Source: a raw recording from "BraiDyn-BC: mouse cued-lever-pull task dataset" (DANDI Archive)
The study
The authors imaged the dorsal cortex of 25 mice over 15 sessions of learning to pull a lever with the right forelimb after a tone for water. The same mice were also imaged at rest and, later, under anaesthesia with sensory stimuli. The collection was made to relate cortex-wide activity to movement and to behavioural change.

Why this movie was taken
It is a resting-state recording made after the day 15 task, with the mouse sated. The female (VGluT1-Cre::Ai162, 137 days) is awake and head-fixed; the lever is free, with no tones or rewards. GCaMP6s in excitatory neurons is seen through intact skull as population activity, not single cells. Left: blue-excited fluorescence. Right: blue minus violet dF/F (-8.1% black to +32.0% white; baseline is each pixel's 25th percentile in this clip); some blood-flow signal remains on vessels. Olfactory bulbs top, visual cortex bottom, left hemisphere left. Excerpt of 59.4 s, 199 frames, each averaging 9 raw frames (about 0.3 s), so faster changes are blurred. No scale. Lever-pulling bouts: 0.0-9.0, 10.6-11.6, 21.0-23.8, 25.1-28.2, 30.6-33.6, 35.2-38.4, 55.7-58.7 s; no licks. Load-sensor body movement is low at about 12-20 and 40-56 s, mostly higher otherwise.

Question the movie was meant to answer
How, if at all, does activity across the dorsal cortex vary over time and between regions in an unprompted awake mouse, and does it relate to spontaneous movement?

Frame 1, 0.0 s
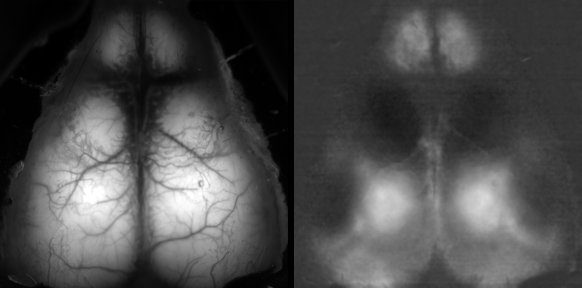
The dorsal cortex is active in a patchy but strikingly bilateral pattern as this awake mouse pulls a lever that earns nothing. Through the intact skull, GCaMP6s reports calcium in excitatory neurons; each point pools many cell bodies, dendrites and axons, so brightness indicates local population activity, smoothed by the sensor's slow decay. Frontal motor areas, limb and whisker somatosensory cortex, midline retrosplenial cortex and posterior visual cortex are linked by thalamic, long-range cortical and callosal connections. In other awake mice, movement and arousal engage much of this network; here sated rest, without tones or water, tests how much of that occurs unprompted.

Now, during a pulling bout, the strongest dF/F lies in matching medial parietal patches, probably hindlimb and trunk somatosensory cortex, with weaker extensions toward posterior parietal cortex. Bracing and postural feedback could drive them, though one frame cannot show this. Visual cortex and the olfactory bulbs are moderately raised, the latter perhaps through sniffing. Frontal motor and lateral, probably whisker, cortex sit low relative to their own baselines, which need not mean silence. The similarity of the hemispheres, despite a right-forelimb task, suggests shared body or arousal signals. Midline signal is less certain because residual blood-flow changes overlie the sinus.

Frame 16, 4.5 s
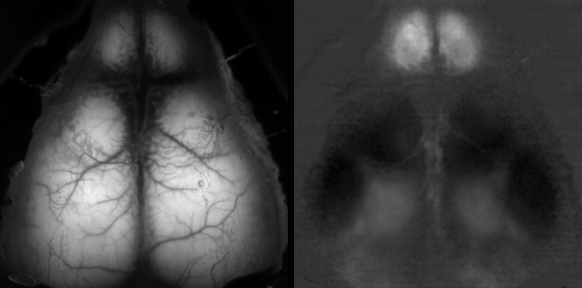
The cortex drops out of its active pattern while the mouse is still within the same pulling bout, so lever pulling alone does not set cortical activity. Whole-body movement is a better match: its 2 s mean falls from 3.0 to 1.1 just as the cortex dims. The medial parietal patches weaken unevenly and visual cortex falls back. At 3.6 s lateral, probably whisker, cortex and small frontal patches rise briefly in both hemispheres, but by 4.5 s nearly the whole dorsal cortex has dimmed, with frontal and lateral areas lowest. The parietal signal falls from about 17% to 4% in 0.6 s, near the speed of GCaMP6s decay, which suggests that shared excitatory drive stopped abruptly, perhaps postural, thalamic or arousal-related, or that inhibition rose; these frames cannot separate them.

The olfactory bulbs instead brighten and stay high, which argues against a uniform change in light. Their VGluT1-expressing mitral and tufted cells are probably driven by sniffing. The midline signal strengthens, then fades, but it follows the sinus and its tributaries, so it is probably largely vascular rather than retrosplenial activity.

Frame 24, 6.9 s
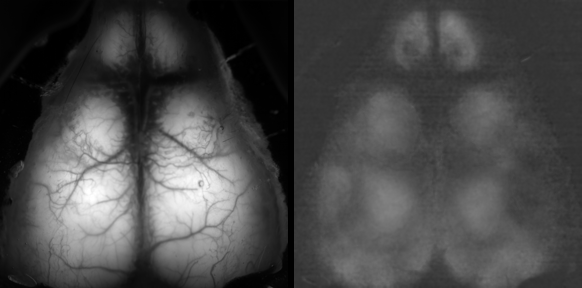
The low state was only a trough: the cortex now cycles through several bilateral patterns within one lever-pulling bout. Anterolateral cortex, probably orofacial or forelimb sensorimotor areas, rises first at 4.8 s while lateral, probably whisker, cortex is still low. After a weak, broader rise, posterior cortex sinks again, reaching its low at 6.3 s just as frontal motor cortex starts to brighten. Lateral patches join about 0.3 s later, at 6.6 s. At 6.9 s both fade as medial parietal and visual cortex strengthen.

Frontal motor and whisker cortex are reciprocally connected in mice, so this frontal-to-lateral order could reflect a whisking or facial movement, with parietal cortex recruited later by posture or by spread through cortical links. Without video of the face and body this stays a guess, and GCaMP6s decay blurs the order. Lateral cortex stays higher on the left at 6.9 s, so the hemispheres are not locked.

The olfactory bulbs fall by 6.6 s as frontal cortex peaks, so their drive, perhaps sniffing, is partly separate. The midline vascular signal also fades.

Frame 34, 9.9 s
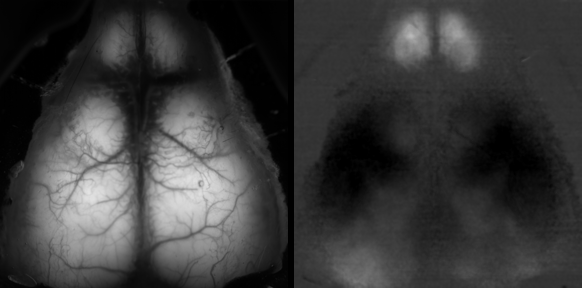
The cortex passes from a selective posterior state through a broader rise into its deepest trough so far. Frontal motor cortex falls by 7.8 s while medial parietal and visual cortex strengthen. By 8.4 s frontal and lateral areas rise again, but a lateral core, probably whisker cortex, stays lower than the cortex around it. This suggests that posture-related or association networks are engaged with little whisker input, although the borders are uncertain.

Frontal areas lead the decline by 9.3 s, and by 9.9 s lateral sensorimotor cortex lies well below baseline, implying that ongoing activity had been sustaining that baseline. Visual cortex, especially on the left, is relatively spared. The drop follows the end of pulling at 9.0 s and a fall in body movement (2 s mean 2.9 to 1.6), so lost motor or sensory drive may contribute. The 4.5 s trough, which came during pulling, also accompanied a fall in body movement.

The olfactory bulbs brighten from about 8.1 s and peak at 9.0-9.3 s as the cortex is already falling. By 9.9 s they have lost nearly half of that peak but are still clearly raised, so they lag the collapse rather than escape it. The midline signal's return along vessel branches supports a vascular origin.

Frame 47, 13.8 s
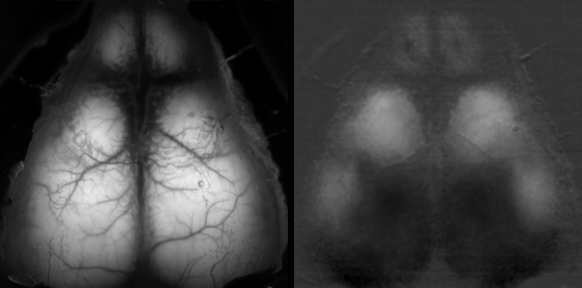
The cortex switches abruptly into a frontal-lateral state after lever pulling has stopped and while measured body movement is low, so neither is needed for strong activity. The lateral trough persists at 10.5 s. With the short pull, a brief bilateral rise at 10.8 s takes in frontal, anterolateral, parietal and visual cortex, probably limb and posture signals plus a shared input. It is already fading at 11.1 s, flickers weakly at 11.7 s and gives way to a renewed lateral trough by 12.6 s.

Frontal motor cortex then ignites in both hemispheres from 12.9 s, and is bright by 13.2 s while posterior lateral cortex is still low. By 13.5-13.8 s the lateral, probably whisker, patches are bright too, consistent with motor-to-sensory recruitment, though a shared thalamic drive could produce the same delay. Medial parietal and visual cortex are below baseline, so activity is redistributed rather than raised globally.

The olfactory bulbs have lost more than half of their earlier level but stay raised until about 12.9 s, then fade as frontal cortex rises, as at 6.6 s. Because whisking and sniffing often go together in mice, this weakens my whisking explanation; an internally generated fluctuation of quiet wakefulness is plausible.

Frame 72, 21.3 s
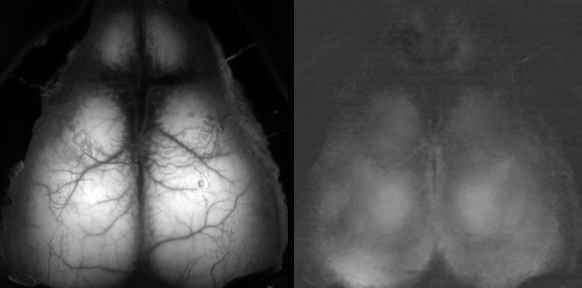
The frontal-lateral state proves stable rather than brief: frontal motor and lateral, probably whisker, cortex stay raised in both hemispheres from 13.8 to 18.9 s while the body is quiet. That outlasts GCaMP6s decay, so excitatory neurons must keep firing or burst repeatedly, perhaps sustained by motor-sensory loops or thalamic drive. The lateral patches vary in strength, the right being notably strong at 17.4 s, while medial parietal and visual cortex stay low.

The olfactory bulbs fall far below baseline by 17.4 s and stay there through 20.1 s, probably because sniffing slows, though blood-flow changes could add to the drop. This further favours quiet wakefulness over active whisking.

The state breaks by 20.1 s, as body movement resumes and before pulling restarts at 21.0 s. Frontal and lateral activity fades, visual cortex rises, strongest on the left, then medial parietal patches return by 21.3 s as the bulbs recover. Their return with movement supports postural feedback, but a shared arousal shift could reorganise all these areas.

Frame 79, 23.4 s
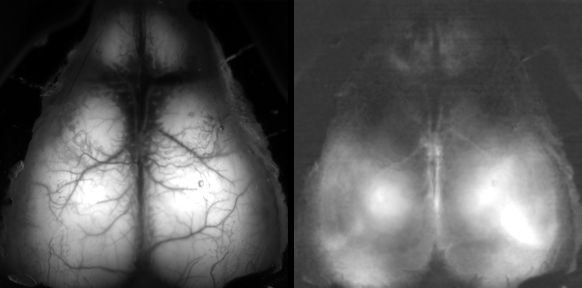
Posterior sensory cortex builds into the strongest activity so far during this pull, but the right hemisphere leads. First the pattern narrows: by 22.2 s frontal motor cortex is low and a lateral core, probably whisker cortex, is at baseline on the right and below it on the left, while medial parietal patches and left visual cortex stay active. By 22.8 s the parietal patches strengthen, as does an arc running posterolaterally from them. Lateral cortex then fills in within about 0.3 s, and by 23.4 s the right arc reaches the top of the display range, so its true peak may be higher.

Right-forelimb feedback should favour the left hemisphere, so it explains this asymmetry poorly. Left-sided whisker contact or posture is possible. The arc lies just in front of visual cortex, where the rostrolateral area between visual and barrel cortex receives both visual and whisker input (PMC12436497). In this mouse under anaesthesia, right-whisker stimulation modestly favoured left posterolateral cortex including the arc's outer end, so the arc may itself be whisker-responsive. Frontal cortex stays low, so lateral activation does not require the frontal rise seen at 13.2 s.

The olfactory bulbs are highest around 22.2-22.8 s and fade as lateral cortex rises, again suggesting separate drive. The midline signal still follows vessels.

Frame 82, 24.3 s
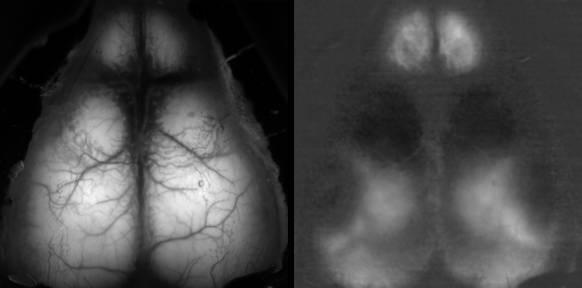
The posterior burst collapses from the lateral side inward, leaving the parietal patches and the posterolateral arc as the last active sensory territory. At 23.7 s the right parietal patch is still strengthening and, like the arc, exceeds the display range, while the lateral, probably whisker, cortex is already fading. By 24.3 s lateral cortex is back at baseline and frontal motor cortex below it, and the arc now stands out in both hemispheres, still stronger on the right. The lateral drive ended first, with postural or association activity, perhaps with some whisker input to the arc, outlasting it. The decline begins before pulling stops at 23.8 s, so release of the lever may hasten it but did not start it.

The olfactory bulbs rebound by 23.7 s and keep brightening as cortex falls, consistent with renewed sniffing. The midline vessel signal vanishes within about 0.3 s, which is fast for relaxation of blood flow. It brightens on both sides of the sinus at once, whereas a sideways shift should brighten one edge and darken the other, so a quick change in venous filling or in depth is more likely.

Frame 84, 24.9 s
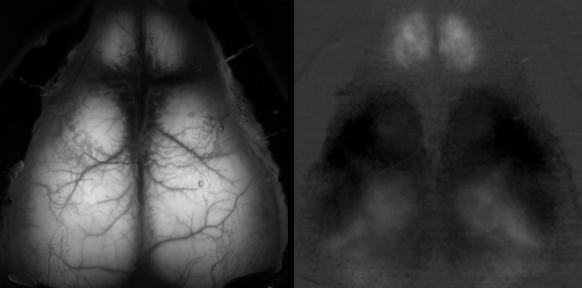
The cortex sinks into a trough like the one at 9.9 s, now deepest in anterolateral cortex, probably forelimb and orofacial sensorimotor areas. These areas reach the bottom of the display range in both hemispheres by 24.9 s, so the true minimum may be lower. Medial frontal cortex falls by 24.6 s, then recovers slightly while its lateral neighbours keep falling, so the two are not controlled as one unit.

The parietal patches and the arc fade steadily but stay above baseline, and visual cortex drops almost to baseline. Their gradual decline fits neurons that have largely stopped firing while GCaMP6s decays.

The trough falls in the pause between pulls, as at 9.9 s, so lost limb drive may contribute. Its bilateral shape suggests a shared loss of drive or added inhibition as well. A blood-volume artefact should be greatest where the burst was strongest, which was posterior, so it fits less well.

The olfactory bulbs dim only modestly, again separate from cortex.

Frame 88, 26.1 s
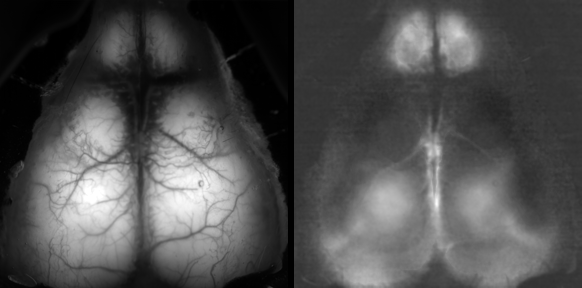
The posterior cortex re-engages as a new pull begins at 25.1 s, while frontal and anterolateral cortex climb out of their trough only to near or slightly below baseline. Visual cortex, the medial parietal patches and the posterolateral arc are all rising by 25.2 s, visual cortex slightly ahead and equally in both hemispheres. The parietal patches then keep building to 26.1 s, when visual cortex is stronger on the left. Recurrence at pull onset supports a link to posture or arousal. The left parietal patch is now the stronger; right-limb feedback could contribute, but the previous pull's burst was right-led, so the bias is not a fixed consequence of pulling.

The olfactory bulbs brighten alongside the cortex, so their earlier opposition to it is not a rule; sniffing and movement may have resumed together.

Paired lines along the sinus and its branches surge between 25.8 and 26.1 s. Their loss around the last release and return in this pull suggest a change in venous filling or pressure during effort, or a small change in depth, rather than retrosplenial firing.

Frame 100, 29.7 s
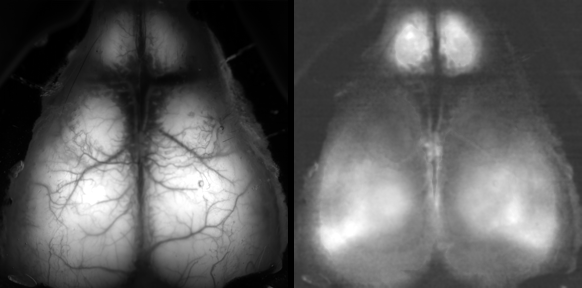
The posterior cortex holds a selective state through the pull, then recruits lateral sensory cortex just after release. From 26.1 to 27.9 s the medial parietal patches and the posterolateral arc stay active, while right lateral cortex, probably whisker cortex, hovers at or just below baseline. By 28.5 s, after pulling stops at 28.2 s, both lateral cortices have risen, and by 29.1-29.7 s they merge with the parietal patches, brightest posterolaterally. Frontal cortex rises only modestly and visual cortex loses about half of its signal as the lateral burst builds, so this is a somatosensory-association burst that does not carry visual cortex with it. Whisking or postural adjustment at release could drive it, as could shared thalamic or arousal input.

This pause brings a burst, not a trough, so letting go of the lever does not by itself silence the cortex. Body movement stays high here (2 s mean 3.4), whereas it dropped with the 9.9 and 24.9 s troughs, so the movement of the whole body matters more than lever contact. The olfactory bulbs start brightening at 28.2 s, just before lateral cortex, consistent with coordinated sniffing and whisking.

The midline vessel lines vanish by 28.5-29.1 s but return by 29.7 s without pulling, so they do not simply track lever effort.

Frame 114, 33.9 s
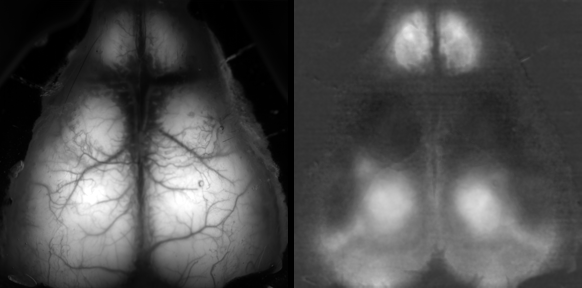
The cortex narrows again from a broad sensory burst to its selective posterior state. By 30.3 s right lateral cortex, probably whisker cortex, spreads activity forward and outgrows the left, where the posterolateral arc is already fading, so the burst turns right-led before pulling starts. Lateral cortex peaks in both hemispheres at 30.6 s, as the pull begins. During the pull, lateral activity recedes, leaving the medial parietal patches, the arc and visual cortex raised. Their persistence to 33.3 s outlasts GCaMP6s decay, implying continued firing, perhaps from postural feedback.

Around release at 33.6 s, frontal and anterolateral cortex return to about baseline by 33.9 s while the parietal patches hold, with a slight gain on the right, so the pattern narrows rather than simply fading. A small spot anterolateral to the left parietal patch, possibly forelimb somatosensory cortex, stands out by 32.1 s. Right-limb feedback could favour this side, but similar spots appeared in both hemispheres near 21.9 s, so the side alone does not identify the limb.

The olfactory bulbs dip by more than half at 30.3-30.6 s, just as lateral cortex peaks, then recover and stay high. The midline lines vanish mid-pull at 32.4 s, return at 33.3 s and vanish again. They brighten symmetrically about the sinus, which favours quick changes in venous filling or depth over slow blood-flow changes.

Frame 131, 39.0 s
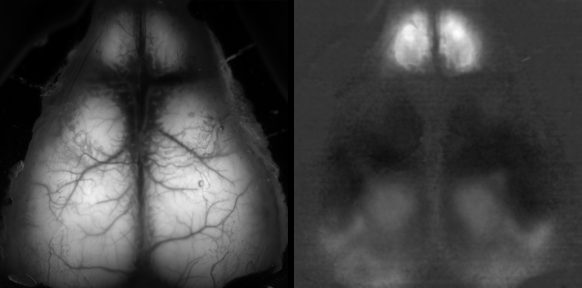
The cortex adds an anterolateral burst to its persistent parietal activity, then loses both, settling into another anterior-lateral trough. The parietal patches stay strong through the pause, with the right already leading at 34.8 s, so pulling is not needed to sustain them; body movement continues through this pause, so postural feedback still could. During the pull, anterolateral cortex, probably orofacial or forelimb sensorimotor areas, rises from 35.7 s and flares in both hemispheres at 36.3-36.6 s, with a smaller frontal rise, as the right parietal patch reaches the display ceiling. The lateral core, probably whisker cortex, rises little, suggesting forelimb or facial movement with little whisker drive.

The burst largely fades by 37.2 s and the parietal patches lose about half their signal by 37.8 s, before release at 38.4 s. By 39.0 s frontal and lateral cortex are below baseline, while the arc and patches remain weakly active. Body movement is falling over the same seconds (2.4 to 1.4).

The olfactory bulbs stay high throughout, probably reflecting sustained sniffing. The midline lines surge repeatedly during pulling and vanish afterward, again suggesting changes in venous pressure or depth. A matching extension now appears anterolateral to the right parietal patch, so this territory is engaged in both hemispheres.

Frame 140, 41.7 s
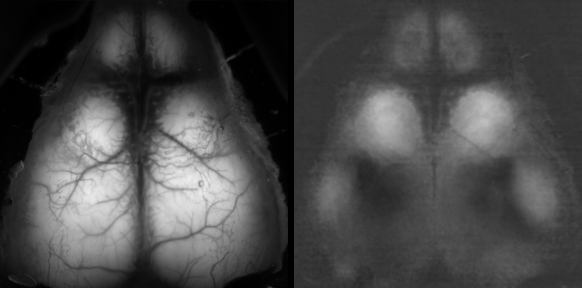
The cortex flips back into its frontal-lateral state as the body quiets, repeating the switch near 13 s and so linking this state to quiet wakefulness more firmly. In other awake mice, lower arousal during rest likewise enlarges fluctuations in anterior lateral frontal cortex and uncouples it from posterior regions (PMC10592480). The parietal patches and posterolateral arc fade by 39.6 s, while lateral sensorimotor cortex falls to the bottom of the display range. Frontal motor cortex rises at the same time, first in small anterolateral spots that spread medially and backward by 40.2 s. Lateral, probably whisker, cortex begins recovering then, slightly earlier on the left, and is bright by 40.5 s.

The lateral patches then fall below baseline at 41.4 s and return by 41.7 s, as frontal cortex dims but stays raised, then surges. Frontal activity therefore does not by itself hold lateral cortex active; shared thalamic bursts probably reach both. This resembles the slow fluctuations shared by the two barrel cortices of quiet mice (PMC8253780), so the frontal-lateral state may consist of repeated bursts.

The olfactory bulbs fade from their long high, consistent with slowing sniffing.

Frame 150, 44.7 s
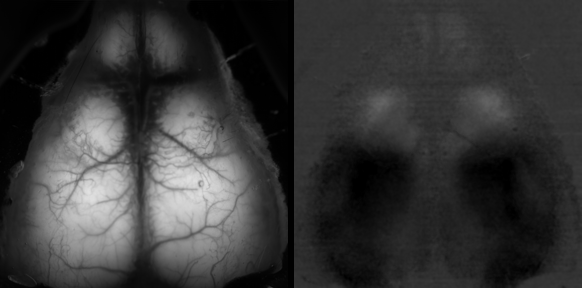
The quiet-state cortex breaks into repeated lateral bursts, then falls into a trough that now includes posterior cortex. Lateral, probably whisker, cortex peaks in both hemispheres at 42.0, 43.2 and 44.1 s, more on the right, and dims between, so its neurons probably fire in synchronous volleys about 0.9-1.2 s apart, though this sampling could hide faster rhythms. Frontal motor cortex never falls below baseline, but it is weaker during the 43.2 s burst, nearly quiet at 43.5 s and stronger at 43.8 s, when lateral cortex is low. A single thalamic burst reaching both, as I proposed, is therefore too simple; partly separate thalamocortical loops are plausible.

By 44.7 s lateral, parietal and visual cortex lie below baseline, a few parts at the display floor, while small frontal anterolateral spots persist. About 86% of the cortex is below baseline, close to the extent of the trough around 10 s. With no pulling and little movement, this suggests an internally generated silent phase, perhaps a synchronised down-state of quiet wakefulness or drowsiness, rather than lost motor feedback. The olfactory bulbs fade unevenly to near baseline, probably as sniffing slows.

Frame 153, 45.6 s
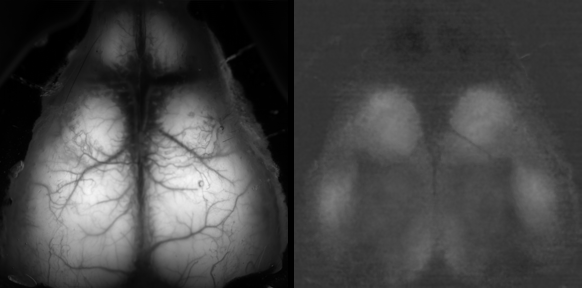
The cortex leaves its silent phase along the midline first, then laterally. At 45.0 s the trough deepens, with much of lateral cortex at the display floor and the frontal spots dimmer, while a faint relative sparing remains along the midline. By 45.3 s medial frontal and retrosplenial cortex form a continuous active band in both hemispheres. This band is broad and flanks a dark sinus, so unlike the earlier vessel lines it is probably neuronal. These areas are densely interconnected in mice, so activity may restart within this medial network and then spread, or shared thalamic drive may reach it first.

By 45.6 s frontal motor and lateral, probably whisker, cortex are bright, retrosplenial cortex is fading, and parietal cortex is back near baseline. Recovery without pulling supports an internally generated down-to-up transition, though drowsiness remains a guess. Medial cortex leads here, so the frontal-first order at 13.2 s is not the only route.

The olfactory bulbs slip only to about baseline, too small a change to read as a separate event.

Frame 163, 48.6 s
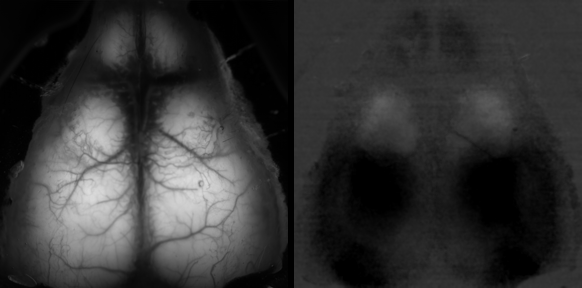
The quiet-state cortex runs through two more bursts and slides into another deep trough, extending the waxing and waning at intervals of about a second. At 46.2 s lateral, visual and retrosplenial cortex drop out while frontal motor cortex stays bright. At 46.5 s, and again at 47.4 s after a dip, frontal, lateral (probably whisker) and retrosplenial cortex brighten together in both hemispheres. The medial-first recovery at 45.3 s is therefore not a fixed order; common thalamic or cortico-cortical drive probably reaches these areas nearly together.

The medial parietal cortex takes little part: it rises only to about 3-4% at each burst, while frontal cortex reaches 16%. It is below baseline again by 48.0 s and reaches the display floor by 48.6 s, with posterolateral cortex also low. Weak postural input to a still body could favour its silence, but the sudden fall suggests withdrawn excitation or added inhibition. Because parietal cortex was not the burst's brightest region, a blood-volume after-effect fits less well. Frontal cortex fades but remains raised, and the olfactory bulbs stay mostly low.

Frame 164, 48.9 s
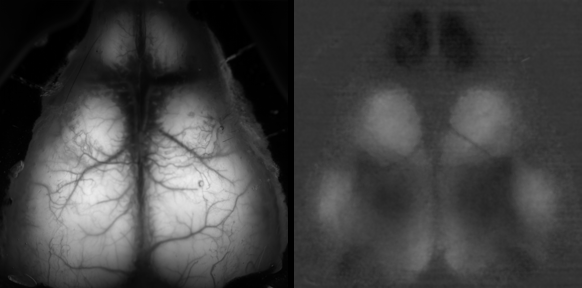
The quiet-state cortex snaps out of its trough within about 0.3 s, with frontal motor, lateral (probably whisker) and retrosplenial cortex brightening together in both hemispheres. Retrosplenial activity forms broad bands flanking the dark sinus, so it is probably neuronal. At this sampling no area clearly leads, unlike the medial-first recovery at 45.3 s, although frontal cortex had never fully switched off. Such a joint rise without pulling and with little body movement fits common thalamic drive or rapid spread through cortico-cortical links.

Medial parietal cortex also climbs steeply from the display floor, but stays just below baseline as the least active cortical territory. Its neurons have probably resumed some firing, so the withdrawal of excitation was brief, yet the burst still favours the frontal, lateral and retrosplenial network over it.

The olfactory bulbs dip slightly further below baseline (about -2% to -4%) instead of rising with the cortex. The step is small, but it shows no sign of the cortical surge reaching them; breathing is not shown.

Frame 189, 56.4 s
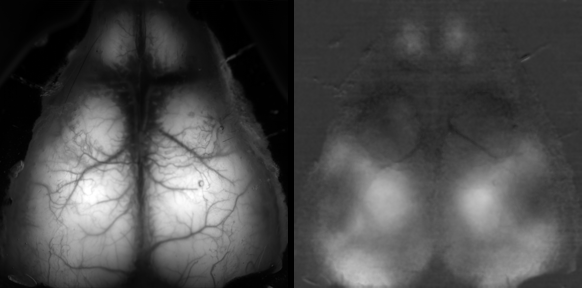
The cortex reverses from its quiet frontal-lateral state into the posterior state as pulling resumes, repeating the switch near 20-21 s. While the body stays quiet, frontal motor and lateral, probably whisker, cortex wax and wane. Frontal cortex peaks at 53.1-53.7 s and lateral cortex surges again at 54.3 s, when frontal activity is already declining. Parietal and visual cortex sink between these surges, and the olfactory bulbs reach or approach the display floor. By 55.2 s the contrast has flattened, before the pull at 55.7 s. An arousal shift may precede movement; in other mice, frontal fluctuations begin to shrink more than 2 s before locomotion (PMC10592480). But a similar flattening at 50.1 s led back to the quiet state, so it does not reliably predict pulling.

Parietal cortex restarts at 55.5 s, at or just before the recorded pull, and the right patch leads the left, which right-forelimb feedback would not predict. By 56.4 s both medial parietal patches, visual cortex and an anterolateral strip, probably forelimb or orofacial somatosensory cortex, are active, while frontal motor cortex and the lateral core are low. Postural feedback fits the parietal and anterolateral activity; the joint recovery of visual cortex and bulbs suggests added arousal and resumed sniffing. The midline lines are absent here, so they do not accompany every moment of pulling.

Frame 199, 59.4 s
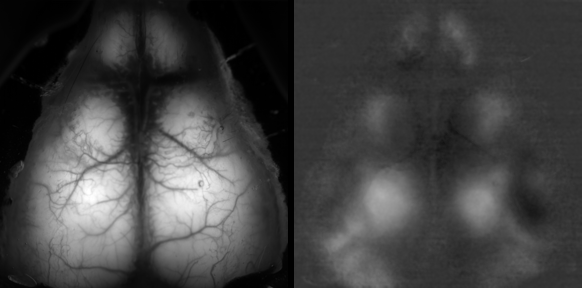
The posterior state peaks midway through this pull, then contracts as frontal and lateral cortex fall into another trough. At 57.0-57.3 s the parietal patches, especially the right, and the posterolateral arc are strongest. By 57.9 s the anterolateral strip is lost and frontal motor cortex is deeply low. The lateral, probably whisker, cortex sinks on the left first, then on both sides by 58.5 s. The trough therefore starts during pulling and while body movement is still high, so lost limb drive cannot have begun it. Parietal activity outlasts it, perhaps sustained by postural input, and by the end is slightly stronger on the left.

Around release at 58.7 s, frontal cortex begins recovering, and by 59.4 s matching anterolateral spots are active while right lateral cortex lags. Similar spots preceded the quiet state near 40 s, but parietal cortex is still active here and the clip ends before any switch.

The olfactory bulbs dip below baseline at 57.3 s and rebound by 57.9 s, again partly independent. Overall, medial parietal activity follows body movement closely across the clip (correlation about 0.9 over 2 s means), whereas frontal and lateral cortex keep fluctuations of their own, within movement and within stillness.

